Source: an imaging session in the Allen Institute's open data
# A 4 Hz rhythm in the inhibitory cells of visual cortex, in a mouse that misses almost every cue

For one hour a thirsty mouse could earn water by licking whenever a striped pattern turned. It let almost every chance pass. Meanwhile the inhibitory neurons of its primary visual cortex kept falling into a shared beat, about four pulses a second, in bouts lasting a little over a second. A change on the screen stopped the beat for about one second, after which a brief rebound made up the loss. A drop of water typically stopped it for more than ten.

The rhythm marks a state of the circuit. It separates a superficial minority, which is most active when the rhythm is strong, from a larger and deeper group, which is most active after water. Within each beat the cells respond in a consistent order, similar to the order in which their activity rises after a visual change. And throughout, the population accurately signals the picture on the screen.

## The circuit and the experiment

Cortical inhibitory neurons come in several families. Parvalbumin (PV) cells act quickly on the cell bodies of excitatory neurons. Somatostatin cells inhibit dendrites. VIP cells mostly inhibit other inhibitory cells and are recruited by arousal. Neurogliaform cells, common in layer 1, spread slow inhibition over the outermost dendrites. In this adult female mouse the calcium indicator jGCaMP8s was targeted to inhibitory cells as a whole, so any family name attached to a group below is a guess.

Eight planes, each 400 µm across, were imaged 10.7 times a second at depths from 38 to 303 µm, from layer 1 to about the bottom of layer 2/3. They held 677 cell bodies, leaving aside cells at the image border and likely duplicates between planes. Activity is given as percentage change in fluorescence (ΔF/F). The neuropil, the mesh of processes between cell bodies, here reports the pooled activity of inhibitory axons and dendrites.

The session belongs to the first stage of change-detection training in which water must be earned (Groblewski and colleagues, 2020, Frontiers in Behavioral Neuroscience). A stationary grating stayed on the screen for 7 to 37 s and then switched directly between vertical and horizontal, 352 times in all. A lick within a second counted as a hit. The protocol gives free water on the first five changes and after every ten misses in a row.

The mouse hit only 8 of the 317 changes on which it had to earn its water. Water delivery was not in the available record, but the ten-miss rule predicts 30 further free drops, and the mouse licked repeatedly after all 30. Failure thus produced a useful experiment: the same visual event, usually ignored, came with water about every two minutes. "Quiet periods" below are the 39 minutes that lay more than 30 s after water and more than 10 s after a lick. Running and pupil size were not available, so quiet need not mean still.

## Most inhibitory cells share a 4 Hz beat

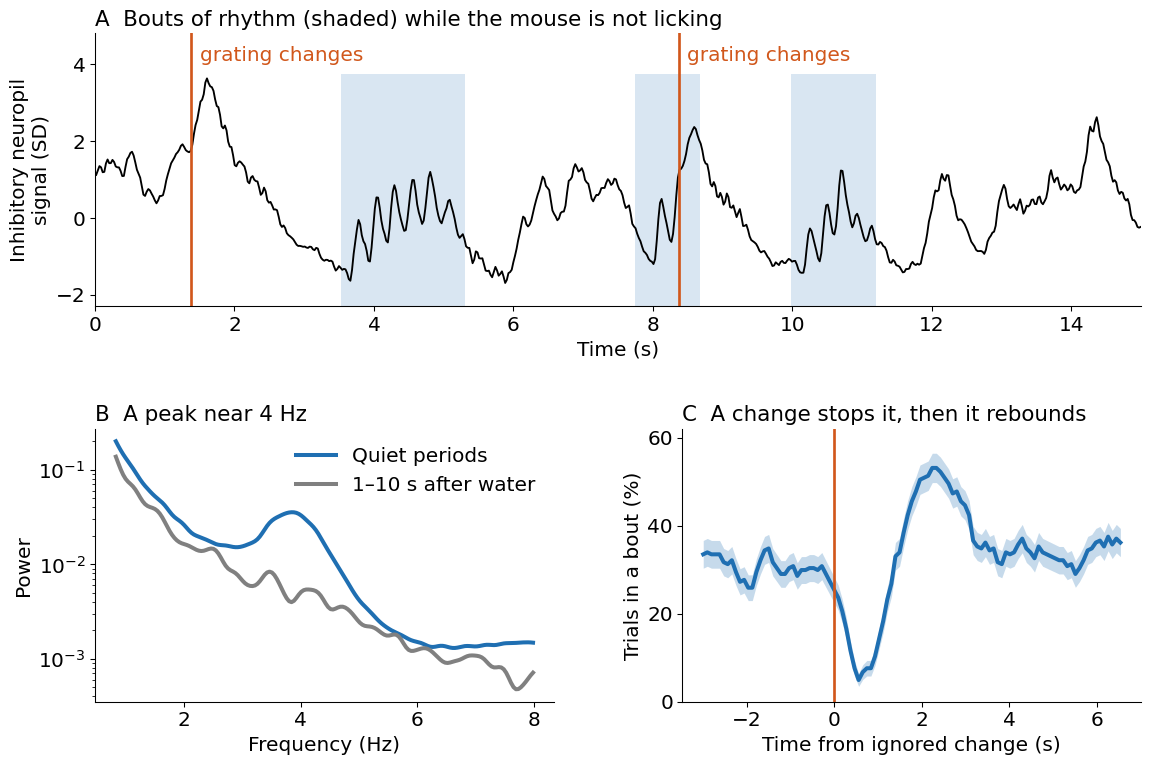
During quiet periods the inhibitory neuropil oscillated at about 3.9 Hz (panels A and B). Bouts came 13 times a minute and lasted a median of 1.3 s, or about five cycles. They filled 32% of quiet time, or 21 to 41% under stricter or looser definitions of a bout. Their share stayed between 29 and 36% in every quarter of the hour. They needed no change on the screen, and still filled 28% of the time when the same grating had been showing for over 10 s.

Cell bodies took part, with 91% locked to the rhythm measured in other planes. Locking in any one cell was modest, and some of it could be stray light from the neuropil, but 77% remained locked with the surrounding signal subtracted in full.

The beat is unlikely to come from pulse or breathing. The planes were visited in staggered pairs, which gives about 43 samples a second and shows that 3.9 Hz is the true frequency and not a disguised heartbeat. Tissue movement should brighten some cells while dimming others, yet 612 of the 616 locked cells brightened in the same half of the cycle.

Bouts began as activity fell away. On average the population rose slightly about a second before a spontaneous bout, and then sank into a lull as the bout started. During that fall 68% of cells became reliably less active and almost none became more active.

Other work has described 3–5 Hz oscillations in the membrane potential of mouse visual cortex neurons (Einstein and colleagues, 2017, Journal of Neuroscience). They have been tied to the loop between thalamus and cortex and likened to the human alpha rhythm (Nestvogel and McCormick, 2022, Neuron). This is probably the same rhythm, seen from the inhibitory side. A lull followed by rhythmic volleys is what one would expect if thalamic cells lost their steady drive and began to burst. The thalamus was not recorded here, however, and similar oscillations evoked by familiar pictures have been attributed to connections within the cortex (Gao and colleagues, 2021, Journal of Neuroscience).

## A superficial minority is most active when the rhythm is strong

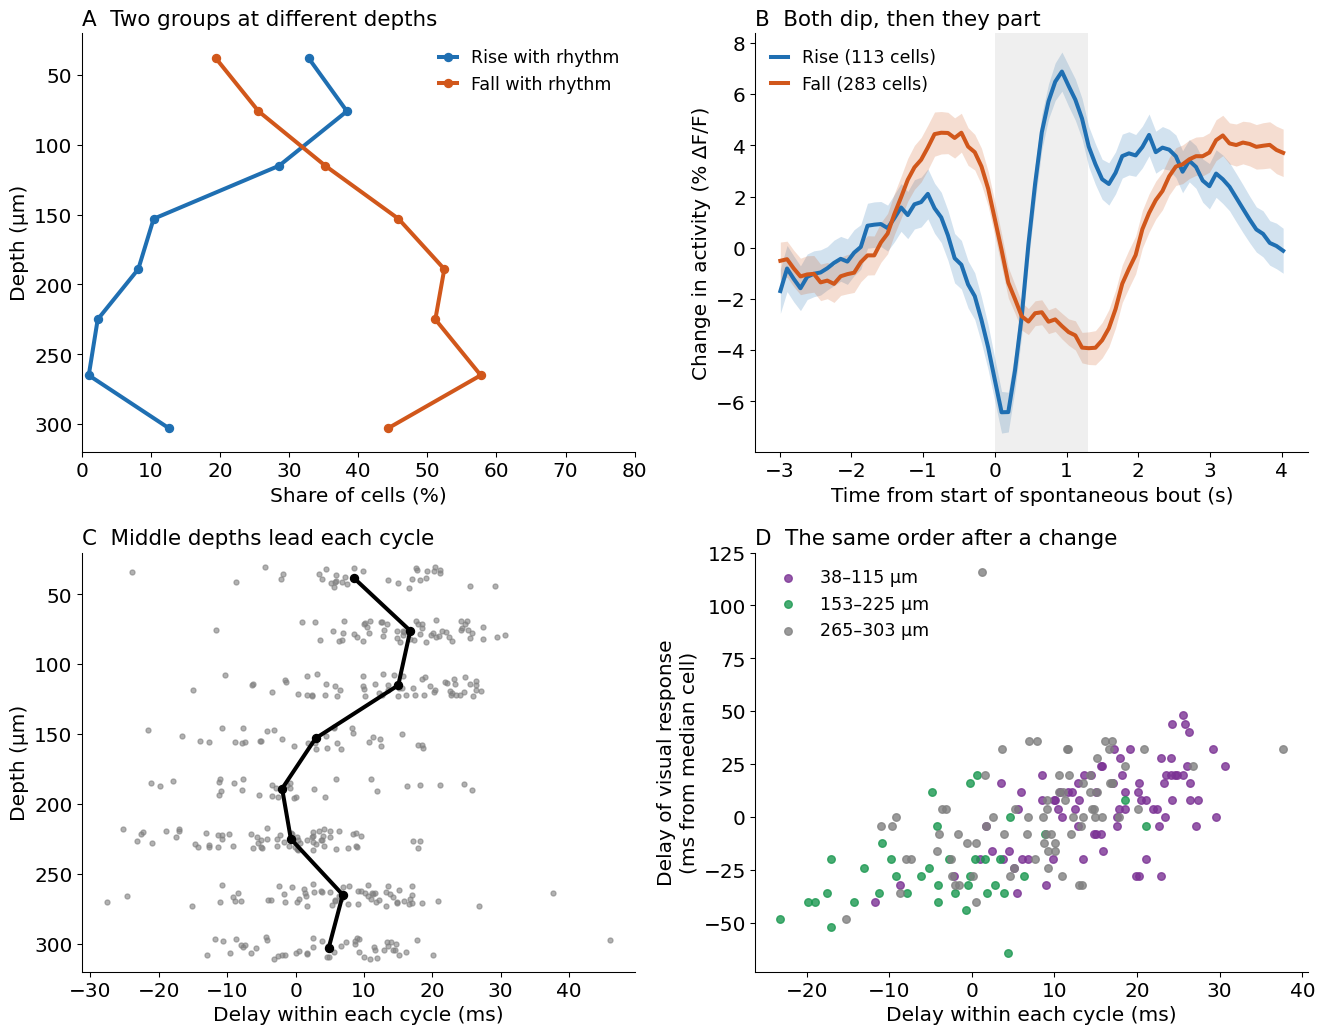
Following the beat is different from being more active overall while it lasts. Over seconds, 283 cells (42%) became less active as the rhythm strengthened, and 113 (17%) became more active. The tie was loose, accounting for about 4% of the variance in a typical cell's slow activity. The two groups are the ends of a continuum, but a cell's place on it was stable, correlating at 0.90 between the two halves of the hour. At the start of a bout both groups dipped. The rising cells then climbed steeply while the falling cells stayed low (panel B).

Depth predicted which way a cell went (panel A). Rising cells made up 33% of the population at 38–115 µm, but only 5% at 153–265 µm. Falling cells made up 19% of the top plane and half of all cells below 150 µm. The deepest plane broke the trend, with 13% rising cells. These did not mirror cells in the top plane, which was imaged simultaneously, so they are unlikely to be leaked signals. Neuropil does not explain the superficial group, since 89% of its members kept their status with the surrounding signal fully subtracted.

The result is somewhat surprising, because layer 1 inhibition is usually associated with arousal. There is a precedent, however. Bugeon and colleagues (2022, Nature) identified imaged cells by their gene expression and found that one neurogliaform subtype, and a putative layer 1 VIP type, were most active in the resting, oscillating state. Those are the natural candidates here. The same study found that putative PV basket cells also favoured that state, which fits less well with the scarcity of rising cells at middle depths in this mouse. If the superficial cells are neurogliaform, each bout may shift inhibition towards the outer dendrites, where feedback from other areas arrives.

## Cells keep a similar order in spontaneous and evoked activity

Each cycle lasted about 260 ms, and the cells were recruited within a narrow part of it. Among the 398 most clearly locked cells, nine in ten fell within a span of 39 ms. Cells at 153–225 µm came first. The deepest cells followed about 7 ms later and the superficial cells about 16 ms later (panel C above). Each cell's delay was repeatable between the halves of the session (correlation 0.81).

In every plane the beat also reached one edge of the field about 13 ms before the other. This gradient lay along the direction of scanning, but the visual response showed no consistent counterpart, so the beat may travel across the cortex as a wave.

A grating change produced a similar order in depth. The middle depths reached half their peak some 20 to 40 ms before the deepest and the superficial cells. The superficial cells started later, whereas the deepest cells started almost as early and kept climbing for longer. Across the 200 cells that could be timed in both situations, delay within the cycle predicted delay after a change, with a rank correlation of 0.63 (panel D above). The correlation was still 0.49 after allowing for plane, position, brightness and the slowness of each cell's signal, so it is not simply a product of the scanning order.

One explanation is that internally generated volleys and visual volleys travel through the same wiring. The leaders may be PV cells with fast, strong feedforward input, and the followers may need local excitatory activity to build first. These are delays in calcium signals, however, and differences between cell types in how long they fire or how quickly their calcium rises could produce the same agreement.

## An ignored change brings a pulse and a dip, and postpones the rhythm

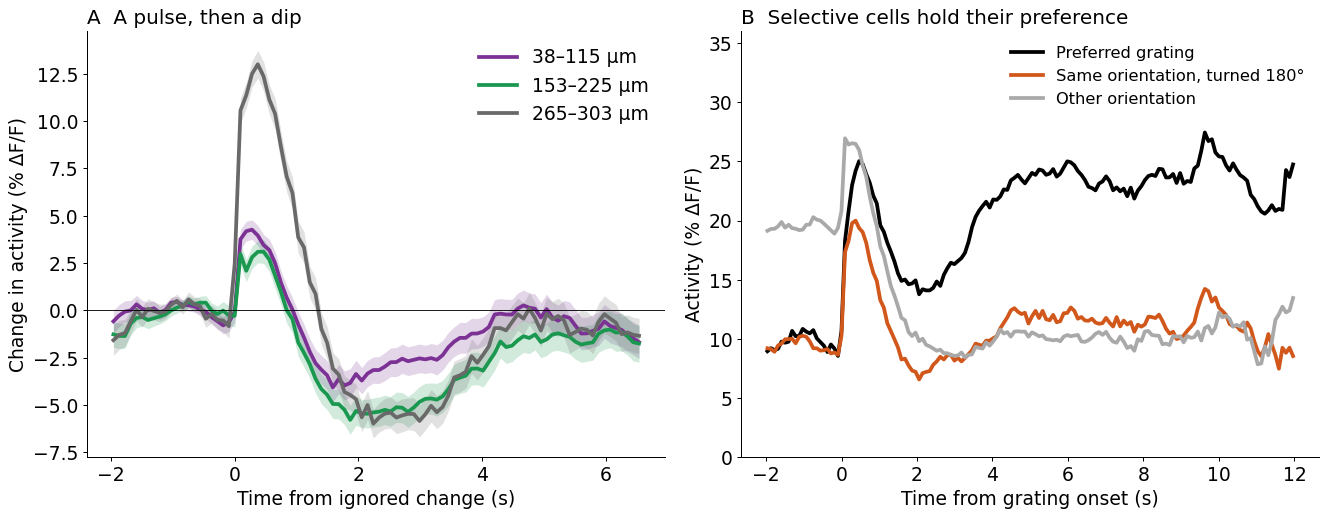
On 224 changes ignored during quiet periods, 49% of cells were excited within the first 0.7 s, where chance would give about 1%. The pulse was concentrated in the two deepest planes (panel A). There 76% of cells responded and the average rise was 12% ΔF/F, against 39% of cells and 3% ΔF/F higher up.

A dip followed at every depth. Between 1.5 and 3.5 s after the change, 55% of cells were below their earlier level and only 5% were above it. The average fall was 4% ΔF/F, and no such fall followed comparable moments without a change. At least as many cells took part in the dip as in the pulse.

The rhythm followed its own sequence (first figure, panel C). It was present 31% of the time before a change, 9% of the time between 0.4 and 1 s after it, and 49% of the time between 1.6 and 2.6 s. By 4 s it was back near its usual level. The rebound appeared in each third of the session, but it only made up for the pause. Over the whole 4 s the rhythm filled 33% of the time, not detectably more than before. An ignored change thus shifts the timing of bouts and leaves their total about the same. Plausibly, the decay of the visual pulse creates the kind of lull from which spontaneous bouts also start.

The pulse did not habituate. In the excited cells it grew from about 10% ΔF/F in the first quarter of these trials to 15% in the last, a modest trend amid large trial-to-trial variation (rank correlation 0.19). Resting brightness barely changed, and the cause of the growth is unknown. The pulse did not depend detectably on how long the previous grating had been shown. Nor was it smaller when the change arrived during a bout (13% against 11%), when the cells started lower and reached about the same level. Einstein and colleagues reported that the rhythm reduces visual responsiveness, but this large stimulus got through to the inhibitory cells regardless.

## The cells signal the picture for as long as it stays

One might expect the response to a motionless pattern to fade within seconds. Instead, 65% of cells distinguished among the four gratings 3 to 6.5 s after onset. The four comprised two versions of each orientation, turned 180° from one another, which should amount to swapping the dark and light stripes. Nearly half of all cells (48%) told two such versions apart. This was true of 68% of cells below 200 µm and 35% above. Preferences were lopsided, with 83% of selective cells favouring the same orientation and about half favouring one particular grating.

Every grating evoked the opening pulse, and preferences stood out most clearly after the dip (panel B above). The grey curve starts high because the other orientation often followed the preferred grating. On trials not used to establish their preference, selective cells settled at about 23% ΔF/F for their preferred grating. They settled at 11% for its reversed twin and 10% for the other orientation. These levels were essentially unchanged at 9 to 12 s. On average, then, the position of the stripes mattered about as much as their orientation. Cells differed, however: 18% of selective cells clearly ranked the twin above both other gratings, and 12% ranked it below both.

The opening pulse already identified the grating on about 90% of held-out trials. One second of population activity did so on 96% of trials at 4 s, and on 91% of the 34 presentations that could be tested at 15 s. Guessing would give 25%, and knowing only the orientation 50%. Accuracy was 93% during bouts of rhythm, and it survived full subtraction of the neuropil. Cells in the same field preferred opposite versions, which argues against stray light from the screen.

Inhibitory cells are generally thought to pool input from many neighbours and to be broadly tuned. Pooling could still give this result if the neighbours all look at the same broad stripe or edge, so that sustained inhibition tracks the local layout of light and dark. That would also explain why so many cells favoured one grating. Small eye movements may keep the input fresh. Whatever the source, the mouse's failures did not come from a lack of visual information in this circuit.

## Water changes the state of the circuit for up to half a minute

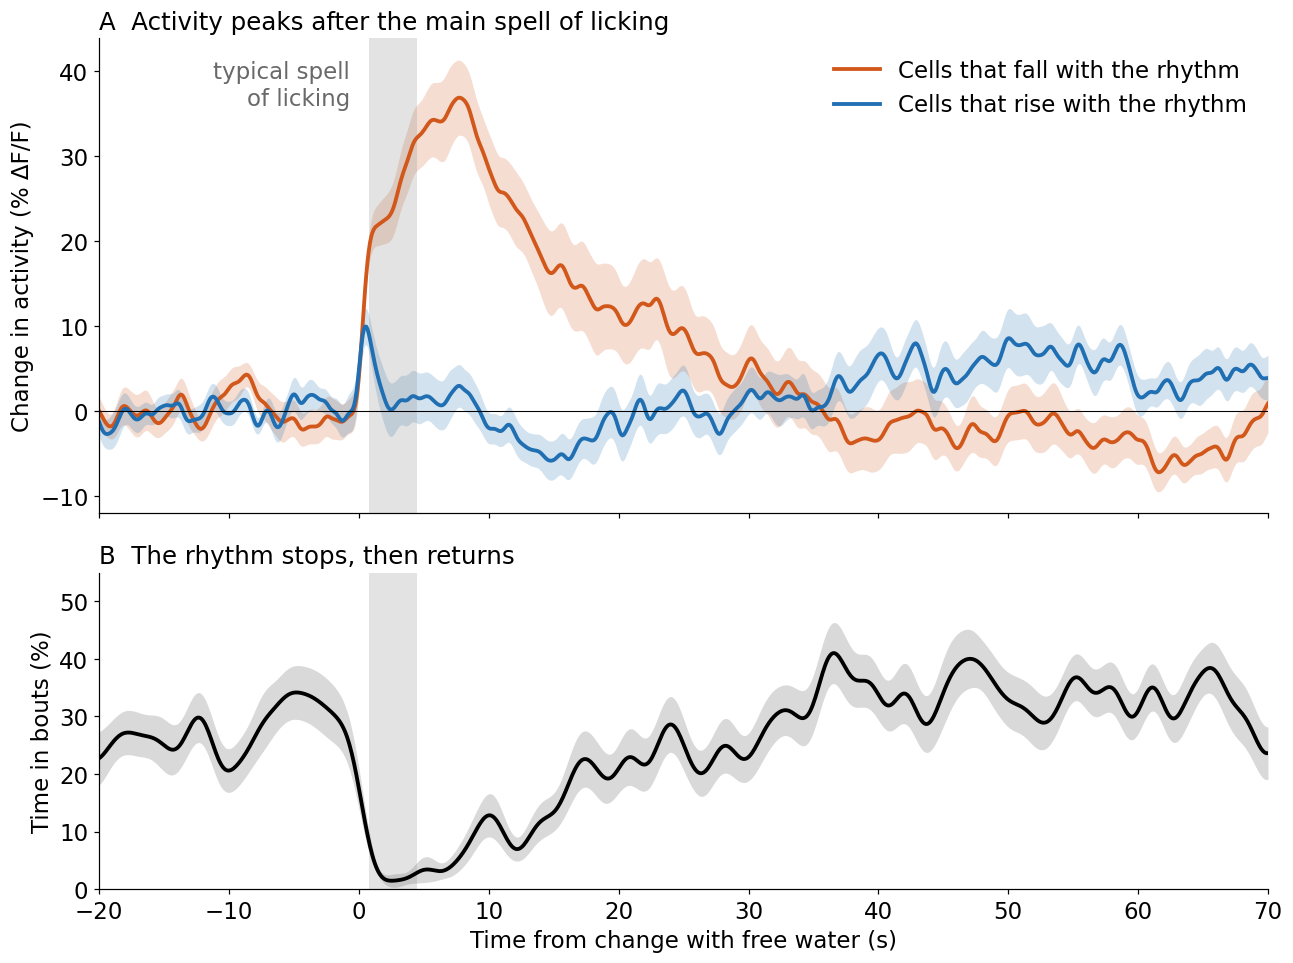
Free water had a much longer effect than the change that accompanied it. Over the next 1 to 10 s the power of the rhythm fell to 27% of its earlier level, and it dropped after 28 of the 29 deliveries that could be followed in full. The first new bout came after a median of 11 to 15 s, depending on how a bout is defined, compared with 2.3 s after an ignored change.

Between 3 and 10 s after water, 62% of cells were more active and 4% less active. A cell's behaviour during quiet periods predicted its response (rank correlation −0.60 between its tie to the rhythm and its response to water). The cells that fall with the rhythm climbed to a peak of 37% ΔF/F, while those that rise with it showed little beyond the brief opening pulse.

The peak came late. Licking began at a median of 0.75 s and its main spell ended at 4.5 s. The falling group peaked at 7.8 s, when the lick rate had dropped from 3.9 to 0.6 per second. Its activity had halved by 14 s and was nearly back to baseline by 28 s. The 68 strongest responders, each rising by more than 50% ΔF/F, lay mostly at 115–225 µm, and only 19% of them were excited by an ignored change. Their depth and weak visual drive suggest VIP cells. Szadai and colleagues (2022, eLife) found that reward recruits VIP cells across the cortex, with slow responses especially common in visual cortex.

This should not be read as a pure reward signal. Seventeen surges of population activity occurred far from any lick or water, and they recruited a similar pattern of cells (correlation 0.68). Dimming of cells at the image border also suggested that the brain often shifted after drinking, so the mouse was probably moving. The shift does not itself explain the activation, whose pattern was nearly the same after small and large shifts (correlation 0.89). It could explain the shallow trough in the rising group near 15 s, which appeared mainly with large shifts. The simplest reading is that water rouses the animal, and that arousal and movement, perhaps acting through acetylcholine, drive one set of inhibitory cells and suspend the rhythm.

## What this may mean for learning

Seven of the mouse's eight hits came within 30 s of an earlier drop of water. It hit 7 of 81 changes in that window and 1 of 236 outside it. The numbers are small, and it also licked more freely after water, so two or three of the seven could be luck. On 12 further changes it licked just too late, at 1 to 1.7 s, where later intervals of that length held about one first lick each. Half of these came long after water. The mouse therefore sometimes reacted to the change, and slowness or low motivation may have mattered as well as incomplete learning. Nothing here shows that the rhythm causes misses, because the mouse missed most changes even when the rhythm was absent.

In this one mouse on this one day, the inhibitory circuit carried the stimulus faithfully while spending most of the hour in a state marked by recurring 4 Hz bouts. That state looks like idling, although arousal was not measured and Einstein and colleagues saw their rhythm at both high and low arousal. The visual change could not lift the circuit out of it for much more than a second, whereas water could. A testable guess is that learning transfers this power from the water to the picture. If so, in later sessions the rebound of rhythm two seconds after a change should disappear, even on trials that bring no water.

